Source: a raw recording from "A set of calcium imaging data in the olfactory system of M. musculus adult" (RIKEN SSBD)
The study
In vivo two-photon GCaMP imaging of the adult mouse olfactory system, from sensory neurons to mitral/tufted (M/T) cells. The experiments compare activity during nasal airflow (natural breathing, artificial sniffing or continuous flow) and during odors at several dilutions.

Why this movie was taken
It is one of a series of short scans of the dorsal olfactory bulb in a living, anesthetized mouse, recording ongoing activity of M/T cell dendrites in glomeruli. The indicator is GCaMP3 (brighter when calcium rises). No odor is listed; sniff times and airflow condition are unknown. Both panels show the same 509 x 509 µm field, 1.99 µm per pixel. Left: gray fluorescence, fixed contrast, lightly smoothed. Right: dF/F against the whole-movie mean (5 µm blur): black no change, red to yellow to white increase, blue to cyan decrease. There are only 3 frames, 0.429 s apart (0.0 to 0.9 s), so each frame is part of its own baseline and colors are relative to a three-frame average. Sniffs cannot be resolved; flicker or banding may be aliasing. No motion or bleaching correction; detector offset not subtracted.

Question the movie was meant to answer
With no odor listed, does dendritic calcium signal change between frames, and if so, where in the field?

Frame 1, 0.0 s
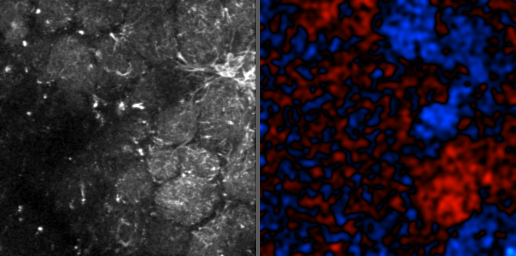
In the olfactory bulb, sensory axons carrying the same odorant receptor converge on one glomerulus, where they release glutamate onto the dendritic tufts of its mitral and tufted (M/T) cells. Juxtaglomerular interneurons shape that drive. M/T dendrites gain calcium as they depolarize and fire, so GCaMP3 reports the output side of each glomerulus. Here the tufts fill rounded, closely packed glomeruli, the largest roughly 120 µm wide, separated by dim gaps probably holding juxtaglomerular cells and vessels. Bright fibers converging between glomeruli are probably dendrites or other M/T processes. With no odor listed, the scan asks whether this network is active on its own; in other work, airflow alone can drive sensory neurons mechanically and pace M/T activity with breathing.

The glomeruli are already out of step. Dendrites in the large lower glomerulus and its smaller neighbors sit above their three-frame mean, while the glomerulus just above, a group farther up, and the neighbor at the lower corner sit below theirs. These patches largely follow glomerular territories, which favors activity shared among each glomerulus's tufts over pixel noise, seen as fine speckle in the dim region. One frame cannot show whether calcium is rising or falling, and raster timing may add to the differences.

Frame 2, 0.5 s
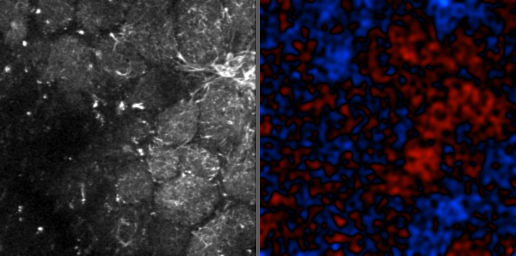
M/T dendrites in many glomeruli have reversed their calcium state within one frame interval, too soon for bleaching to explain and in opposite directions in adjacent glomeruli. Tufts in the large lower glomerulus dropped from above to below their mean, most strongly in its lower half (about -5%) and only slightly in the half facing the small pair, as firing and glutamate drive probably eased and calcium was cleared. The far-side glomeruli along the upper edge fell as well. The glomerulus above the small pair, its immediate neighbor and much of the group farther up climbed from below to above their means, and one member of the small pair is now clearly raised, by about 5%, while its partner on the same scan lines sits near its mean. Bright fibers stayed in place, arguing against sideways movement.

High and low zones form rough bands across the scan and shift between frames. A rhythm shared by many glomeruli, perhaps breathing, could produce this because each is scanned at a different moment, and it could split the large glomerulus too. That cannot explain everything: the large glomerulus on the far side fell below its mean while glomeruli on similar scan lines rose, suggesting real differences in timing or input.

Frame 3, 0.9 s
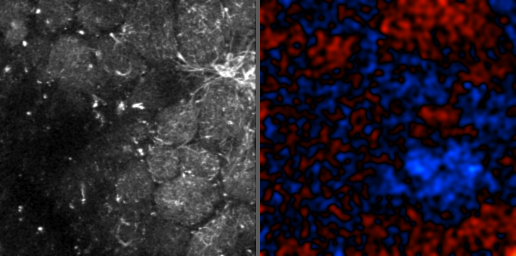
M/T dendrites have shifted calcium state again, so this network fluctuates without a listed odor. The small glomerulus that was clearly raised has fallen to about 8% below its mean, and its close partner to about 6% below. This fits dendrites clearing calcium as firing and glutamate drive ease. Tufts in the large lower glomerulus have changed over internally: the half facing the small pair has now fallen (about -5%) while the lower half has recovered most of its earlier drop. Tufts in the upper glomeruli, the large far-side glomerulus and the lower-corner glomerulus are above their means.

From top to bottom, the high, low, high zones could be roughly one cycle of a shared rhythm sampled during each scan. Faster companion scans of the dorsal bulb, also without a listed odor, show several glomeruli oscillating at about 2.7 to 2.8 Hz, within the 2 to 4 Hz breathing range of anesthetized rodents [PMC7378796], so breathing is plausible, though three frames cannot establish it here. Scan timing alone does not explain why the glomerulus just above the small pair stays raised, mainly in its upper half, while its immediate neighbor, on the same lines, falls. Local receptor input or inhibition probably differs between them. The fibers again hold position, and the larger isolated bright spots keep their brightness within about 1%, even close to the small pair, which makes a focus shift an unlikely main cause. The darkest region shows only speckle, but a weakly labelled patch beside the fiber bundle dips slightly, so faint tissue is not all silent.

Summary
Olfactory sensory axons drive mitral/tufted (M/T) dendrites within each glomerulus, and juxtaglomerular interneurons adjust that drive. GCaMP3 brightens as these dendrites gain calcium and dims as they clear it. Glomerular layout and the bright fibers held position throughout, while calcium state changed by about 3 to 8% in many glomeruli.

At 0.0 s, dendrites in the large lower glomerulus were above their three-frame mean, as were far-side glomeruli along the upper edge. Those in the glomerulus above the small pair, several farther up and the lower-corner glomerulus were below theirs. At 0.5 s, much of this pattern reversed: the lower half of the large glomerulus fell, while one small neighbor and the middle and upper group rose. At 0.9 s, the small pair and the upper half of the large glomerulus were low, while the uppermost, far-side and lower-corner glomeruli were high.

Opposite changes in neighboring tissue argue against bleaching. A shared rhythm sampled by the scan, probably breathing, plus local differences in input could explain the pattern. Faster companion scans of the dorsal bulb show several glomeruli oscillating at about 2.7 to 2.8 Hz with no odor listed, within the 2 to 4 Hz breathing range of anesthetized rodents [PMC7378796].

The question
Partly. M/T dendritic signal changes between frames with no odor listed, most clearly in the densely labelled glomeruli. The large lower glomerulus goes from high at 0.0 s to partly low at 0.5 s, then its low half changes over at 0.9 s; its small neighbor goes from high at 0.5 s to low at 0.9 s; the far-side glomerulus goes from low at 0.5 s to high at 0.9 s. The darkest region shows mostly speckle, but its weak labelling could hide activity. Three frames cannot give a rate, a cause or a reliable order among glomeruli. Each frame also contributes to its own baseline. Steady bright spots make a focus shift an unlikely main cause, but small shifts remain possible, so spontaneous firing, airflow drive and breathing motion are not separated.

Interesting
1. Calcium patches mostly follow glomerular outlines, yet a few glomeruli are split. The decrease covers mainly the lower half of the large glomerulus at 0.5 s and the upper half at 0.9 s. The clear splits separate earlier-scanned from later-scanned lines, with much weaker differences along the lines, as expected if a fast rhythm is caught at different scan times. Moderately sure. Test with fast line scans or resonant imaging alongside recorded breathing.

2. At 0.9 s, part of the glomerulus above the small pair is raised while its neighbor on the same scan lines is low; at 0.5 s, the small pair also differ from each other. Same-line contrasts cannot come from scan timing alone. Receptor input, airflow sensitivity or inhibition may differ, or the mix of tufted and mitral dendrites, which lock to different sniff phases [PMC7378796]. Moderate confidence that the differences are real, low for the cause. Test by averaging many sniffs, blocking the nostril and blocking inhibition locally.

3. The larger isolated bright spots hold within about 1% while nearby tufts swing by several percent. They could be quiet cells, cells with saturated or leaked indicator, or autofluorescent material. The smallest spots are too noisy to judge. Low confidence in identity. Test with odor stimulation, a second emission channel and histology.

